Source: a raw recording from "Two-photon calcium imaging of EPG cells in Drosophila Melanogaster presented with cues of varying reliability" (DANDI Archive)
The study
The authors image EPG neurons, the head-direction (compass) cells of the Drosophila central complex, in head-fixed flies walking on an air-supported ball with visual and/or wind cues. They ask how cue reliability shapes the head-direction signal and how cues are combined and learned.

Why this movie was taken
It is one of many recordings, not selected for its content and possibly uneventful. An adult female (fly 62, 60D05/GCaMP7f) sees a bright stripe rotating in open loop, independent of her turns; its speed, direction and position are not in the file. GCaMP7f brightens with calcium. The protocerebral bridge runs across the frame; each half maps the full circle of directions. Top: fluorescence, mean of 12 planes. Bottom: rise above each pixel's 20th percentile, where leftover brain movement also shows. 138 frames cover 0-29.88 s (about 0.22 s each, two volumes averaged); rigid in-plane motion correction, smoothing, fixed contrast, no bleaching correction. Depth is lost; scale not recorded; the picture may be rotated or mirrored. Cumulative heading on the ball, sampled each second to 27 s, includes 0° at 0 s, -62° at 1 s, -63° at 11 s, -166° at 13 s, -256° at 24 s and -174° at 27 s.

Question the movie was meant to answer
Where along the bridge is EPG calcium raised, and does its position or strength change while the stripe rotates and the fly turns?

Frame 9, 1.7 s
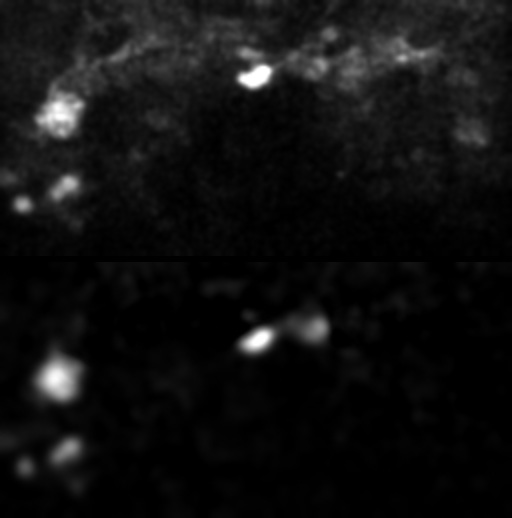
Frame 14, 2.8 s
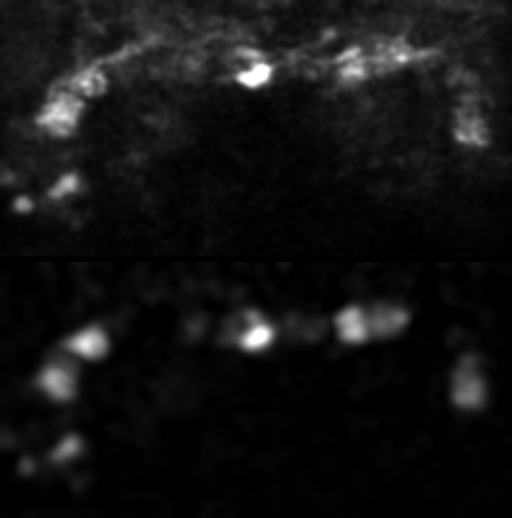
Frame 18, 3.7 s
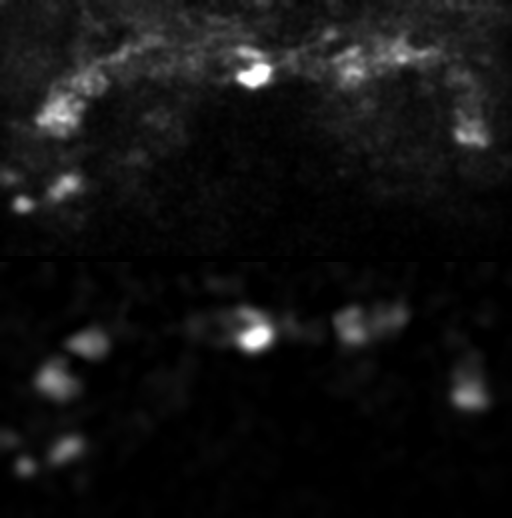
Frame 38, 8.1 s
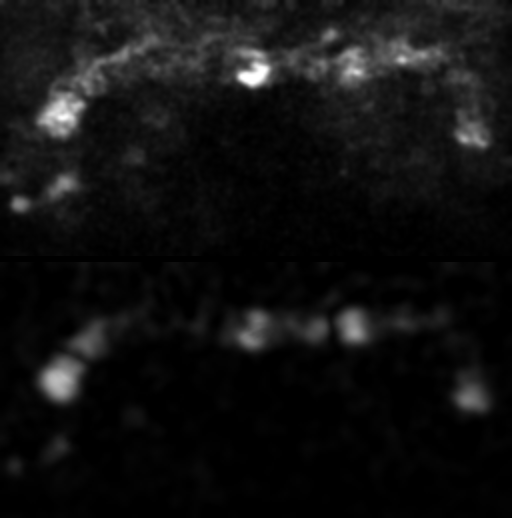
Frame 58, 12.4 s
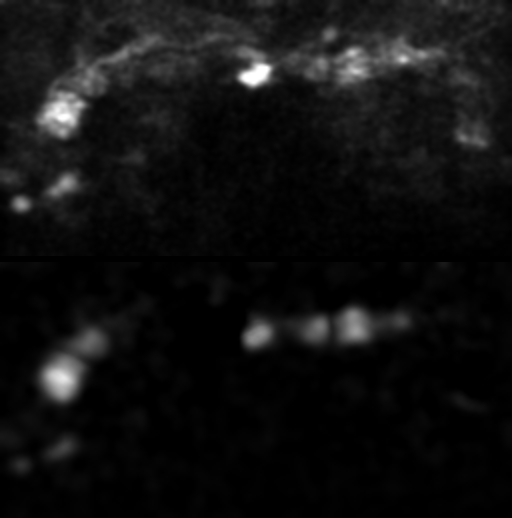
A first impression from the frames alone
A weak second bump may already circle the ring while the main bump stays pinned. Before the bump first makes a full circuit, a weak matched second location appears inward of the main peak at 2.6-2.8 s. It moves on to the far tip and midline by 3.3-4.1 s and meets the main bump across the wrap. Far-tip and midline activity recurs near 8.1, 10.9 and 13.5 s. This looks like a faint copy travelling in the direction the full bump later takes. Inference: weak stripe input may drive a subordinate bump that global inhibition normally hides, so what the notes call rocking could include partial laps. Ring attractors are expected to favour a single bump, so a persistent moving minor bump would be informative.

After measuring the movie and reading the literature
A brief second spot on the fly compass
While a stripe spun around a fly, a faint second spot of activity, matched in both halves of its compass map, flared repeatedly beside or opposite the main one, but it moved along the ring in order in only one of the six early stripe laps we inferred, so it does not circle steadily.

EPG cells should hold one bump of activity, seen once in each half of the bridge. The first reader suspected a fainter copy already circling while the main bump stayed pinned.

The test that matters most, position against the stripe, cannot be run because stripe position is not in the file. The test that can be run speaks against circling. In six inferred early laps a matched minor rise occurs each time, but it moves from L3/R7 to L2/R8 in order in only one. Such rises are common enough that six of six proves little.

A second place is nevertheless seen. At 2.6 s L3 and R7 light together while L7 is bright and the glomeruli between are dark. Activity then passes to L2 and R8, lingers about two seconds, and L8/R2 takes over. The halves agree even after image shift is regressed out, although R8 correlates 0.68 with sideways shift. Strict two-peak frames number 7 of 138 in this movie, none before frame 63; 16 and 7 of 138 in two other open-loop movies; none in a third or in the closed-loop movie.

New activity recurs every 1.9 s across the whole movie and in five of five open-loop movies from three flies, but not in the one closed-loop movie, and averaging does not explain that difference. I infer a stripe lap near 190 deg/s; Methods list 180 and 200. The link from this rhythm to the early minor spot is partial. Frames 1-62 alone are not significant (p=0.22; 0.06 in the expected band). L3/R7 follow the rhythm; L2/R8 do not. Pooled phases do run in order from L3 to L8, as they do late in 038 but not early. L7 fires in step with L3, so no bump circles evenly.

Averaging could have produced the appearance. Each frame averages two volumes and 12 planes, and calcium decays slowly. A single jump leaves two peaks for one to five frames, early co-activity shrinks from ten frames to one under slower assumed decay, and only one early frame shows both places rising by the strict rule. A sticky bump tugged by a fast stripe is my preferred reading at about 55%, a single fast-jumping bump about 33%. The mechanism is untested.

Jumps of the bump to visual cues are known. What may be new is a matched second locus during fast open-loop rotation, not found in the source passages read; the relevant figure was unavailable.

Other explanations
1. One bump jumping fast, with calcium decay and two-volume averaging making it look double: about 33%. For: decay-sensitive co-activity; only one strict both-rising frame in 1-62; a simulated single 180 deg jump leaves two peaks for 1, 2, 3 or 5 frames at decay factors 0.45, 0.6, 0.7, 0.8. Against: frame 13, and runs of 4 frames in 038, only marginally too long. A jump there and back within one 0.22 s frame could even make frame 13.
2. A steady subordinate bump circling with the stripe (the first reader's idea): about 5%. Ordered travel in 1 of 6 early laps, uneven phases, lingering.
3. Movement, focus or blur: about 4%. Against: both halves agree after shift is regressed out and there is a dark gap. Unresolved: R8 correlates 0.68 with sideways shift; depth movement cannot be seen in a mean of 12 planes.
4. A rhythm of the fly's own turning, or another shared clock: about 3%. Heading is given once per second, too coarse to test a 1.9 s rhythm well; I did not test it.
5. A 3.8 s stripe lap with 1.9 s as harmonic: low. 103 has a 1.90 s peak and no 3.8 s peak.

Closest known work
Nearest, PMC5306390 (opened, by passages): bridge model; cites Seelig and Jayaraman 2015 for a bump that locks to one of two stripes and jumps between them; its model bump slides or jumps to cues. Same: cue-driven jumps. Differs: a single bump, no fast rotating stripe.

PMC12321575 (opened, by passages): same data; bump follows a shifted cue or does not move. Differs: no second bump in the passages read.

PMC5440168 (opened, by passages): EPG imaging in the bridge, one bump per half; cue jumps can reset the bump. Differs: mostly darkness.

PMC9584540 (opened, by passages): theory of one- and multi-bump rings; calls Drosophila single-bump. Differs: designed multi-bump networks.

PMC11065082, PMC4699100, PMC13450861: search results only, not opened. Left as possibly new: a matched second locus during fast open-loop rotation, with a shared 1.9 s rhythm.

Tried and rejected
Steady laps: rejected. Strict two-peak detection: 0 of 62 early frames. Early-only period test: not significant overall. Decay-corrected co-activity: sensitive to decay. Single-jump simulation: explains short overlaps. Image shift: does not explain L/R agreement, but R8 correlates 0.68 with it. Frame averaging as the reason closed loop lacks the rhythm: rejected. Early 038 phases: weak and disordered. Midline blob Rb: 35% saturated, not used. Not possible: one- versus two-bump fits on unsmoothed single volumes, and phase against true stripe position.

